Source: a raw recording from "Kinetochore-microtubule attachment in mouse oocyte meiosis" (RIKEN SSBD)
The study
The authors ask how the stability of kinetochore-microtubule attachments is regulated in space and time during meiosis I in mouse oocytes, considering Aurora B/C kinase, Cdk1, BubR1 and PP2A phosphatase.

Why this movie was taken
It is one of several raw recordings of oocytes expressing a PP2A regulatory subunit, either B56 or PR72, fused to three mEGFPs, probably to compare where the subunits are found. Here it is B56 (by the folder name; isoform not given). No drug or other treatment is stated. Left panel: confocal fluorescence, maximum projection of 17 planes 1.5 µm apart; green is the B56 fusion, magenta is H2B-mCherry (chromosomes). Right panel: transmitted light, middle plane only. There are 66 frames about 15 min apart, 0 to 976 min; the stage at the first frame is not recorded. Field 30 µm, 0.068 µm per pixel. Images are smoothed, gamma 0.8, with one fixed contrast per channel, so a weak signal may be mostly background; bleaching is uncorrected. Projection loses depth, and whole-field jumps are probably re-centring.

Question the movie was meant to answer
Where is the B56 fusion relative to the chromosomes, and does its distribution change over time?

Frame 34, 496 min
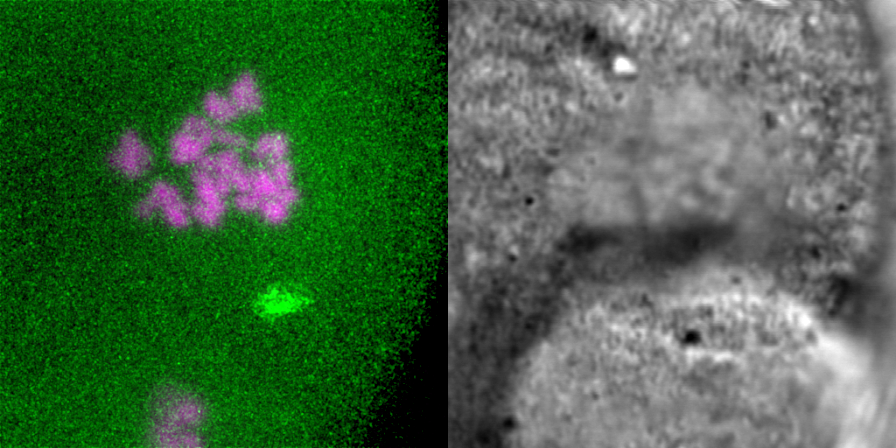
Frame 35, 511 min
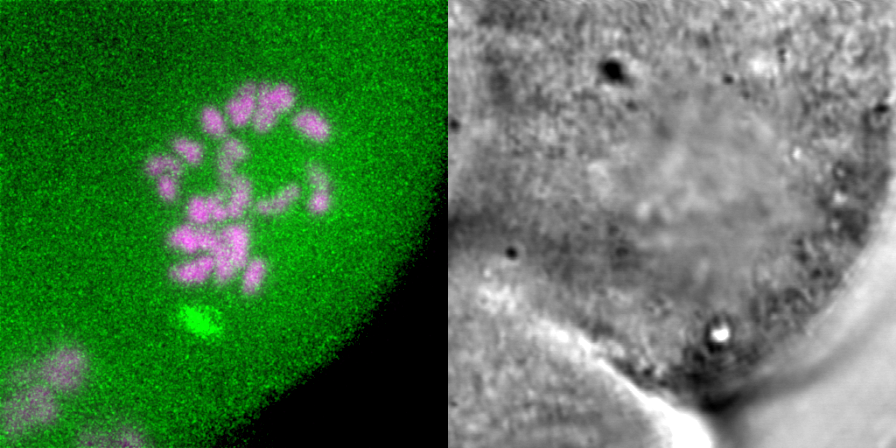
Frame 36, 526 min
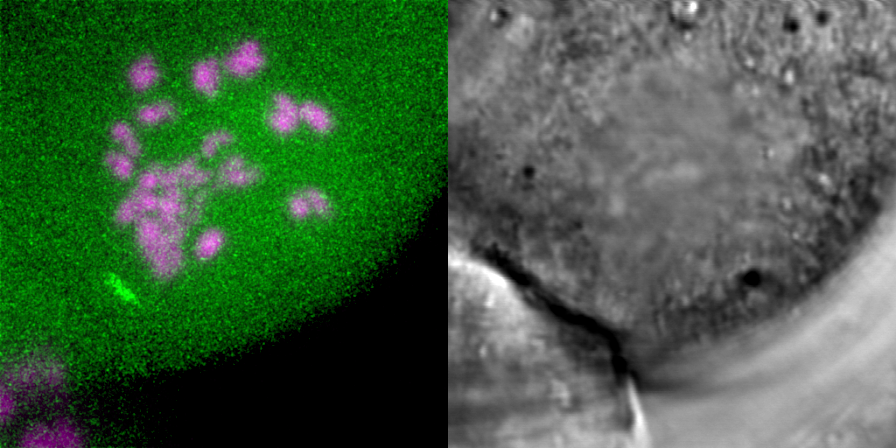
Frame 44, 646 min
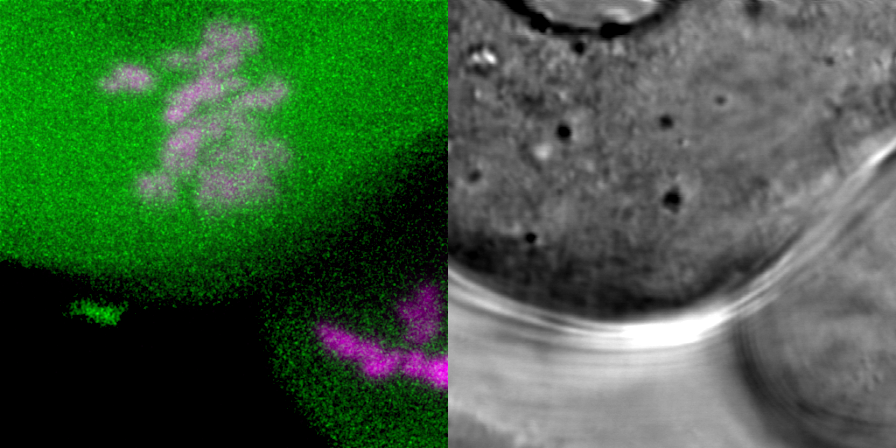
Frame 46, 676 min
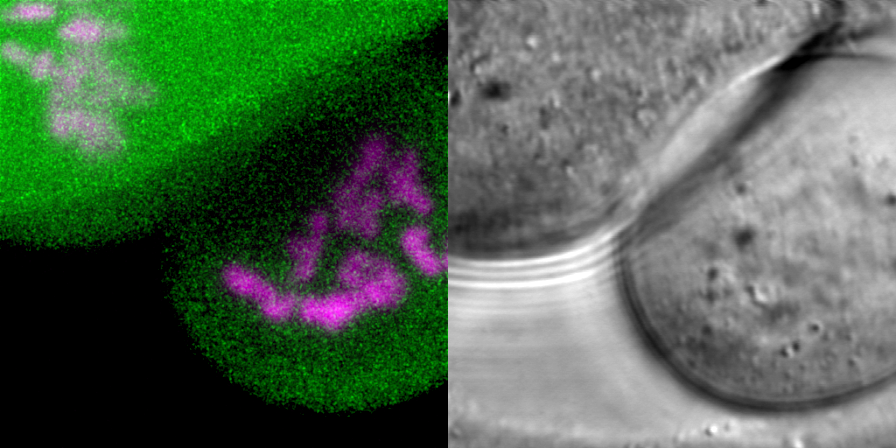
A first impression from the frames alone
The polar body slides past the B56-rich midbody remnant, which stays with the egg. Seen: at 556 min the polar body's chromosomes lie on one side of the B56 structure. By 586 min they lie on the other side, a relative shift of roughly 20 µm estimated by eye. Over the same interval the offset between the B56 structure and the egg's chromosomes barely changes, and it drifts only a few µm through 661 min, so simple in-plane rotation of the whole egg does not explain the shift. Inference: the polar body became free to move between about 556 and 586 min, which would bracket abscission more tightly than the later rupture does. The remnant then sits just outside the egg outline, apparently tethered to the egg rather than to the polar body. Established knowledge: midbody remnants can be kept by one daughter, and mouse meiotic midbodies can carry material that matters to the egg. The notes record only that the polar body shifts away.

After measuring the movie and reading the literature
Polar body drifts off, leaving midbody remnant behind
In one of four mouse eggs examined, the first polar body slid about 15-20 µm along the egg surface about three hours after chromosome separation while a bright speck, probably the leftover of the division bridge, stayed beside the egg; this does not show when the final cut happened or that the speck is attached.

What cannot be tested comes first. There is no 3D stack, midbody marker, membrane marker or photobleaching, so the spot's identity, its attachment and the time of abscission stay open. The full pattern is seen in one of four B56 oocytes.

A mouse oocyte expressing 3mEGFP-B56 divides at about 400 min. A green body appears between the separating chromosome sets and becomes intense at 496 min. Position and timing make it probably the midbody or its remnant.

The slide is real. Measured within each frame, and so immune to re-centring, visible polar body chromatin lies about 4.5 µm left of the green body at 541-571 min and about 15 µm right of it at 586 min, reaching 23 µm by 661 min. The polar body is cropped, so the jump of 20 µm compares different parts of it; the outline gives nearer 15 µm. The outline had begun creeping by about 526-556 min.

Does the body stay with the egg? Its distance from the egg chromosomes is 12-13 µm across the slide and 14.4-15.4 µm from 601 to 661 min, while a dark gap opens to the polar body. Three measurements qualify this. That distance rose 6 µm overall. The body passed from inside the egg silhouette to outside it. Against a second landmark, a vacuole, it drifted about 12 µm over frames 37-45, 5 µm of it during the slide. The polar body moved the opposite way against the vacuole, so the slide survives, but strict fixity of the body does not. Some rolling of the egg, flattened by the maximum projection, is very likely part of the picture. Rolling alone would need a hidden depth offset close to the whole stack, which is unlikely but not excluded.

The abscission date does not follow. A cut polar body need not move at once, a slack bridge would be invisible, and polar body green was already about a third of egg green beforehand, without a clear step. Adhesion to the zona or loose confinement could also hold the body near the egg.

Siblings help little. In L13 a blob separates from visible polar body chromatin, but it also moves about 24 µm relative to the egg chromosomes. L21 loses its blob after three frames and L4 shows none. The two PR72 movies are not valid negatives.

The source record does not discuss this and the paper was not available. The nearest opened paper, PMC10654508, already places the mouse remnant between egg and polar body and puts abscission after metaphase II is established; a review places it at the egg cortex. What remains is one live example of a polar body leaving a probable B56-bearing remnant behind: modest, and worth 3D tracking.

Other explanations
1) Egg roll about an in-plane axis, seen through the maximum projection. For: the spot moves from inside the silhouette to outside the rim and drifts up to 12 µm against the vacuole. Against as sole cause: spot and nearest PB chromatin go from 4-5 µm to over 11 µm apart and a 13 µm gap opens; a rigid body would need a hidden depth offset of about 24 µm, nearly the full stack, beforehand. Sole cause about 0.15; contributor about 0.8. The projection could exaggerate the slide and can create apparent fixity or contact.
2) Bridge intact but slack or invisible. For: PMC10654508 reports midbody arms persisting at metaphase II. Against: nothing seen linking spot and PB. About 0.25, compatible with sliding.
3) Spot stuck to the zona or loose in the perivitelline space. For: outside the egg outline from frame 40; drifts against the vacuole; L13 blob does not follow the egg chromosomes. Against: spot-to-chromosome distance 14.4-15.4 µm over 41-45. About 0.35, compatible with sliding.
4) Spot at 586 is a different object. Against: found in every frame 34-42 with small steps. About 0.05.
5) Re-centring, splicing or cropping. Re-centring cannot alter within-frame vectors; cropping does inflate the size of the jump. As full cause under 0.03.

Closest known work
Nearest: PMC10654508 (opened), mouse meiotic midbody and remnant. Same: MKLP1 signal stays in a distinct space between egg and PB into metaphase II; remnants are suggested to be abscised from the egg, and abscission not to occur until after metaphase II is established. Differs: in the passages read, no PB sliding past the remnant and no B56.
PMC13689505 (opened; review): the mouse remnant remains cortex-proximal between egg and PB, inside the zona, not freely released. Same location; no tracking of PB displacement in the passages read.
PMC7760350 (opened): in ascidians the PB1 midbody remnant stays with the zygote after PB1 removal. Same idea; different species and method.
PMC12401136 (not opened): bovine piezo-ICSI and PB position; background only.
Left as new: one live example of a mouse PB leaving the remnant site, and B56 signal in a probable meiotic remnant. No paper on the latter found in checks, which cover titles and abstracts only.

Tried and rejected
Automatic brightest-spot search went to field edges or noise in frames 28, 30, 32, 43 and 46 on; unused. In L13 the positions it gave for frames 38-41 are likewise not the blob. PB circle fits at 44-45 are cropped; radius taken from 46-49. Vacuole fit at frame 36 wrong; only x from 37-45 used, as a rough landmark. Green PB/egg ratio is too depth-dependent to date abscission. PR72 movies rejected as negative controls after viewing further frames.

